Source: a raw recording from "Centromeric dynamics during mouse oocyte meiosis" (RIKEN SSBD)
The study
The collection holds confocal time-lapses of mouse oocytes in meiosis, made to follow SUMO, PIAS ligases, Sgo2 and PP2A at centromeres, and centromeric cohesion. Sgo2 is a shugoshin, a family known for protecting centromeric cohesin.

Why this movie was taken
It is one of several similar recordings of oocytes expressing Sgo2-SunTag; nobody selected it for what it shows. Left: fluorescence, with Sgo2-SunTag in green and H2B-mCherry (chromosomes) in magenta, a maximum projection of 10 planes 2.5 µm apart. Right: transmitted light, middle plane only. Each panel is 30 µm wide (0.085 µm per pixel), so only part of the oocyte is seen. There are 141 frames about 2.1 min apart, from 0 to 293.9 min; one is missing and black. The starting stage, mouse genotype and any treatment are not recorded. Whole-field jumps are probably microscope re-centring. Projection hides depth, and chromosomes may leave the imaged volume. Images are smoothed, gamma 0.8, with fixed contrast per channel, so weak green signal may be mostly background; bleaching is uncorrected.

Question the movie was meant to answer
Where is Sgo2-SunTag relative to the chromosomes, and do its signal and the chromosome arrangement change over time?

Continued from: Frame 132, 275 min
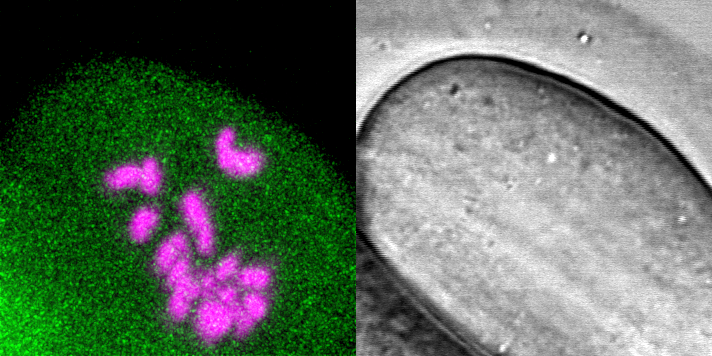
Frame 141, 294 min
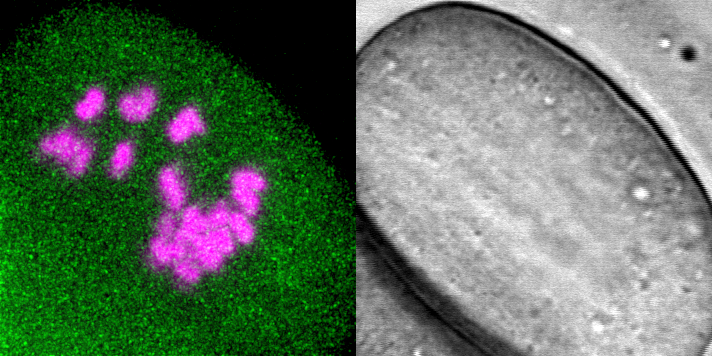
The cell ends the recording still redistributing condensed chromosomes, with neither a metaphase II plate nor two coherent anaphase sets. The two rods meeting at a waist come apart by 277 min, favouring adjacent chromosomes, although sister separation is possible. The cortical V becomes a four-lobed mass by 281 min and two bodies by 286 min, which move to about 4.5 µm apart by 288 min and then hold. One stays bent, and together they look larger than the original V, so the short rod lost in depth has probably returned beside it. Sister separation remains possible, so this V is now weaker evidence for a joined dyad.

By 294 min several bodies form a loose arc beyond a cluster about 9 µm wide. Streaks along the cell persist, so microtubules probably still move chromosomes without stable bi-orientation.

Sgo2-SunTag stays cytoplasmic to the end. Across the movie the chromosomes repeatedly rearranged without persistent detectable centromeric foci, so centromere protection here remains untested.

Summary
A mouse oocyte separates homologues in meiosis I; in other work, Sgo2–PP2A shields centromeric cohesin so sisters stay paired [PMC5612927]. This oocyte began with condensed, incompletely aligned chromosomes, probably bivalents in prometaphase I. Until 76 min, bodies left and rejoined the plate, including a round body that parted from its end at about 13–17 min and again at 48–67 min, probably as kinetochore attachments were adjusted. Between 76 and 80 min the plate split into two sets about 14–15 µm apart, fitting anaphase I. Laggards followed without visible H2B bridges, and the cortical set's laggard had joined its mass by 109 min. A cleft and bulge formed beside the midzone from 84 min, beginning what is probably the first polar body; complete closure was not seen. The cortical set compacted and pressed close to the outer cortex by 118–130 min, opened into a bowl by 155 min and a band by 174–181 min, then scattered at 212–218 min. It partly regathered by 269 min but ended dispersed and condensed, without a metaphase II plate.

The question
Partly. The movie clearly answers the chromosome part: alignment with excursions (0–76 min), segregation (78–80 min), compaction (97–128 min), then spreading and scattering (155–294 min). It does not establish where Sgo2 sits on chromosomes. Sgo2-SunTag signal is diffuse in cytoplasm and weaker in both halves of the presumed spindle. A band near the equator stays behind between the separating sets at 80 min, so it is probably not chromosome-bound. The signal becomes more even later, but focus, re-centring and bleaching prevent measuring a change in amount. No centromeric foci persist at any stage. Three sister recordings do show foci, in meiosis I and again after the first division, so the tag can report centromeres. Here foci of similar contrast could be lost in the grainier cytoplasmic signal, so low expression or unbound SunTag reader is more likely than true loss. After 97 min the chromosomes followed are probably in the polar body, where a sister recording also shows few or no foci.

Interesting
1. The oocyte entered anaphase within about 10 min of its outlier regaining near-contact with the plate, with a body still protruding (69–80 min). The checkpoint may have tolerated incomplete alignment; other work proposes that a critical mass of attached chromosomes is enough [PMC3220673]. Confidence is moderate, because projection hides attachment. Kinetochore, Mad2 and securin imaging, with checkpoint inhibition, would test this.

2. This oocyte lacks the Sgo2 foci seen in three sisters of the set. Weak expression is the simplest guess; altered Sgo2 recruitment cannot be excluded. Confidence that bright foci are absent is high, but dim ones could be missed. Staining endogenous Sgo2 and the SunTag reader in the same oocyte would separate these.

3. In the probable polar body, about 23 by 35 µm, condensed chromosomes scattered at 212–218 min, partly regathered, and formed no plate. About 17–19 bodies could be distinguished, closer to 20 dyads than 40 chromatids, so a disorganised spindle is favoured over wholesale sister separation. Scattering is certain; its cause is not. A sister's polar body chromosomes also spread without a plate, so this may be usual there. Tubulin and centromere labels, full chromosome counts and Rec8 staining would distinguish the causes, with the oocyte's own chromosomes as comparison.

